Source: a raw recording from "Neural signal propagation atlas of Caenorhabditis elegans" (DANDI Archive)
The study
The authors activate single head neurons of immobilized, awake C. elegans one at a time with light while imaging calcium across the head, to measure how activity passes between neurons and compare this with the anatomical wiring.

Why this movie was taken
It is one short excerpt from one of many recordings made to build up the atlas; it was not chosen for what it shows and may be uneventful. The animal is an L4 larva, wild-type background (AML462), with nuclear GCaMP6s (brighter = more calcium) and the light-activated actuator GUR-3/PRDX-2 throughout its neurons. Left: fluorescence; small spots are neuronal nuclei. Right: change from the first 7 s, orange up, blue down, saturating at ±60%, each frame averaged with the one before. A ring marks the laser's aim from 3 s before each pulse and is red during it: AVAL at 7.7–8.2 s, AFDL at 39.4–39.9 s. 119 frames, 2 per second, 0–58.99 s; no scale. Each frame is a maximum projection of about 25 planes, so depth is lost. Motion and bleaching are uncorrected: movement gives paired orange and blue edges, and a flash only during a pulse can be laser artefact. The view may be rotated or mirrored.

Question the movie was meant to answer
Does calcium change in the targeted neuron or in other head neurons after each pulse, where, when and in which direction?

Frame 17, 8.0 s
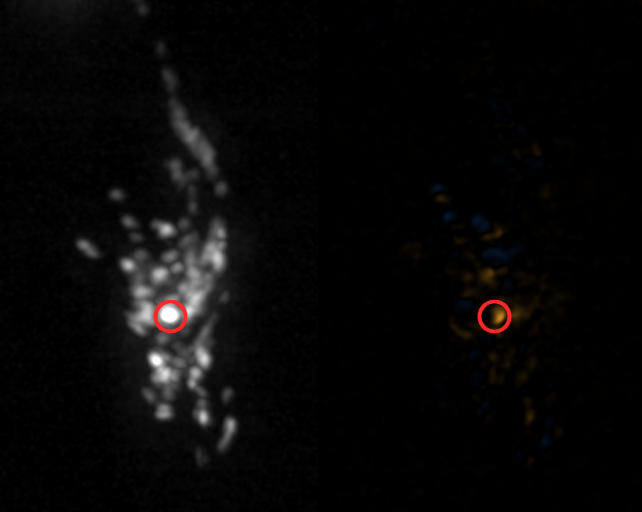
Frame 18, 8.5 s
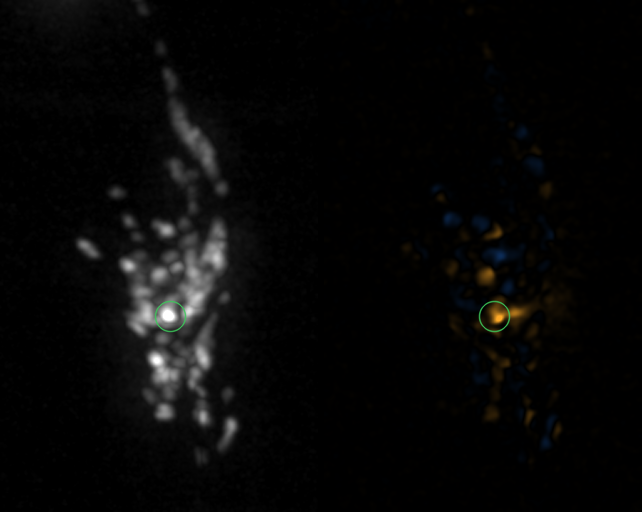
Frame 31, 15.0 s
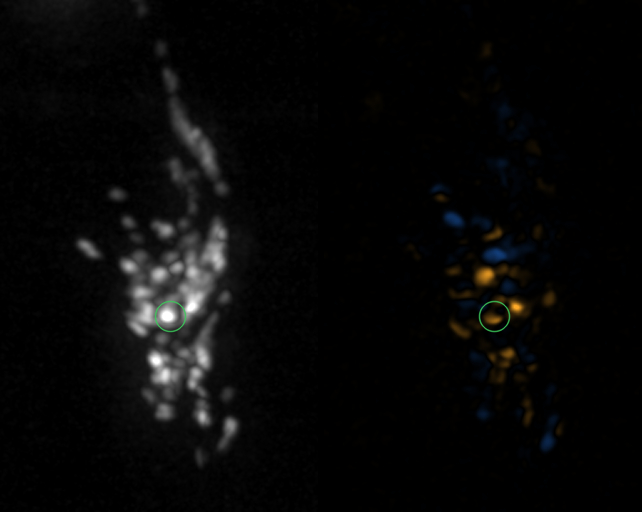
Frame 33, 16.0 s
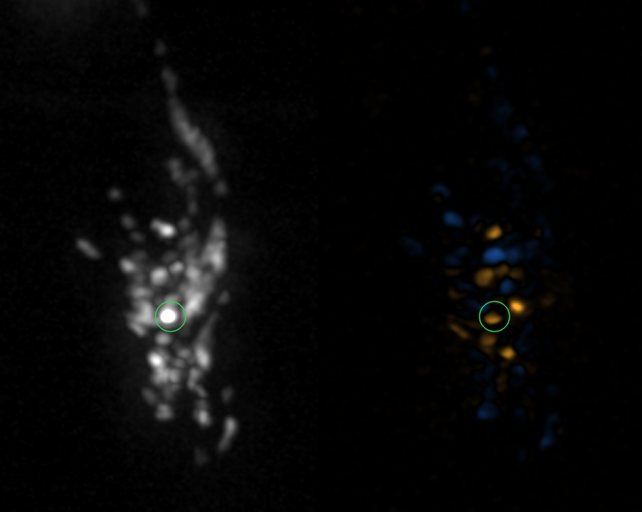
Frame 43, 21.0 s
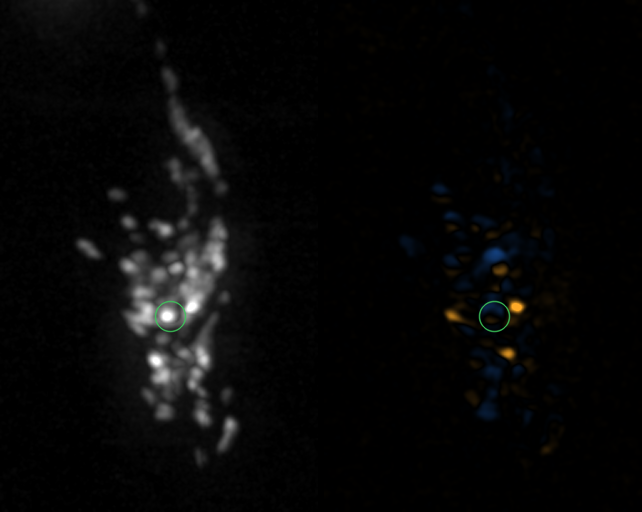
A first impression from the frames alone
Both pulses raise calcium in cells on the same side of the target more clearly than in the target itself. Seen: each pulse is followed within a second by a rise just outside the aim, on the same flank and at a similar distance. Both rises outlast the light by many seconds, while the aimed spots mostly flash and fade. At 8.5 s the signal fans out away from AVAL, unlike a single compact nucleus, although frame averaging still includes the pulse there. Established: the actuator is in all neurons, so any lit neuron can be excited. Inference: a constant aim offset, light spreading to one flank, a target nucleus lying off the aim, or one group receiving input from both AVAL and AFDL could each explain it. If light reaches neighbours, apparent downstream responses close to a target need caution.

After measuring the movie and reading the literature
Nuclei right of both laser targets brighten
In one worm, after 2 of 2 laser pulses a different nucleus just to the right of the target brightened within about half a second and stayed bright for seconds; the targets changed too, and whether stray light or signalling between neurons caused it is untested.

What could not be tested comes first: the flank nuclei are unnamed, their depth is lost, and neither further pulses of this recording nor actuator-free animals were available. The cause is therefore open.

What is seen is narrow. In one larva, after 2 of 2 pulses, a nucleus just to the right of the aim brightened within the pulse frame or the next. Beside AVAL the rise was 46%; beside AFDL it was about 31-45%. Both remained raised for more than five seconds and then declined. The steps of 0.25-0.39 dwarf anything at those spots in 82 other windows, where the largest was 0.12. Each spot ignored the other pulse, so no shared downstream group is involved. Maximum projection could merge overlapping nuclei, and residual depth motion is not excluded. The change panel's frame averaging does carry pulse light into 8.5 s, so timing comes from the fluorescence panel.

The headline contrast with the targets does not survive. The AFDL-aimed nucleus rose 50% in the pulse frame and 77% by frame 91, although it had begun to rise just before the pulse. AVAL is clipped in the fluorescence panel; in the unclipped change panel it gains about 15 points against about 19 for its flank, on a noisy baseline.

Similar displacement with different cells suits light spilling onto neighbours, and every neuron carries the actuator. Against this, the flash sits on the aim, the far flank of pulse 2 lags by a frame, and haze direction differs between pulses. The authors report target-only photobleaching and silence in most close neighbours. I put direct excitation at about 40% and fast true signalling at about 37%, in effect undecided.

Other worms do not establish a general bias. In 10 pulses from 5 movies, an immediate step in a near nucleus was to the right twice and to the left once, by a test that missed one known case. The rightward sector was largest in 5-7 of 10 at any latency, against 19-26% at control sites, but the two strongest examples, after ASHL and AVER pulses, rose gradually over about six seconds, and RIG and ADLR responded on target. The test was devised after seeing the pattern, pulses share worms, and tissue is uneven.

The nearest paper is the source itself, which already allows that some neighbours respond. Off-target stimulation is a recognised limit of two-photon optogenetics in mouse. What is left here is two documented cases whose cause is untested.

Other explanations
1. Fast genuine signal from each target to a nearby partner, about 37%. For: responses are what the atlas measures; the AFDL-aimed nucleus, and possibly AVAL, changed; gradual flank rises in other2 and other4 show that neighbours can be recruited. Against: two separate partners at a similar displacement is a coincidence. No wiring check was possible because the cells are unnamed.

2. The cell mainly hit is not the ringed nucleus (depth overlap or target offset), about 13%. For: AVAL's rise is small. Against: flash in the ring, AFDL-aimed nucleus rises. Projection prevents a test.

3. One shared group downstream of both targets, under 3%. Against: 0-3% cross-response.

4. Motion, focus, flicker or display artefact alone, about 5%. Against: registered, parity-matched, no comparable step in 82 other windows. Residual z-motion cannot be fully excluded.

5. Spontaneous activity coinciding, about 2%. Steps of 0.2 or more occur in 0.81% of nucleus-windows in this movie.

6. Tissue layout as a rival for the cross-worm rightward excess: open.

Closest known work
Nearest: PMC10632145 (opened in passages), same strain and method. It says most close neighbours do not respond, which leaves room for some that do. What is left here is only two individual cases of near-neighbour rises with their timing and displacement.

PMC11228852 TWISP (opened in passages): same strain, says in-soma illumination helps avoid neighbours, shows AIYL with AIMR and AIML responses; no direction analysis in the passages read.

PMC13014349 (opened in passages): mouse two-photon off-target stimulation of proximal neurons is a recognised limit; different animal, actuator and optics.

PMC10846536 (opened in passages): mouse, optical spread and photostimulation precision.

PMC5001837: listing only. A search for worm-atlas reanalysis of neighbour effects found none.

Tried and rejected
- Shared downstream group: rejected by cross-response.
- Motion, flicker or chance alone: disfavoured.
- "Targets flash and fade": rejected for AFDL; for AVAL clipping misleads, and the unclipped panel shows a rise nearly equal to the flank's.
- Constant haze direction: rejected.
- Aim offset in the flash: not found, low precision.
- General direct-light bias to the right: not supported by immediate steps.
- Control-site comparison: no control sector reached a 0.14 relative rise; with absolute change that threshold is meaningless (27% exceed it), so only the win rate is used there.
- Pseudo-pulse z scores of a check: few overlapping windows, not relied on.
- Maps through maximum projection and one-pixel, three-plane smoothing cannot separate overlapping nuclei; the change panel's two-frame averaging carries pulse light into 8.5 s, so onset was taken from the unaveraged left panel.

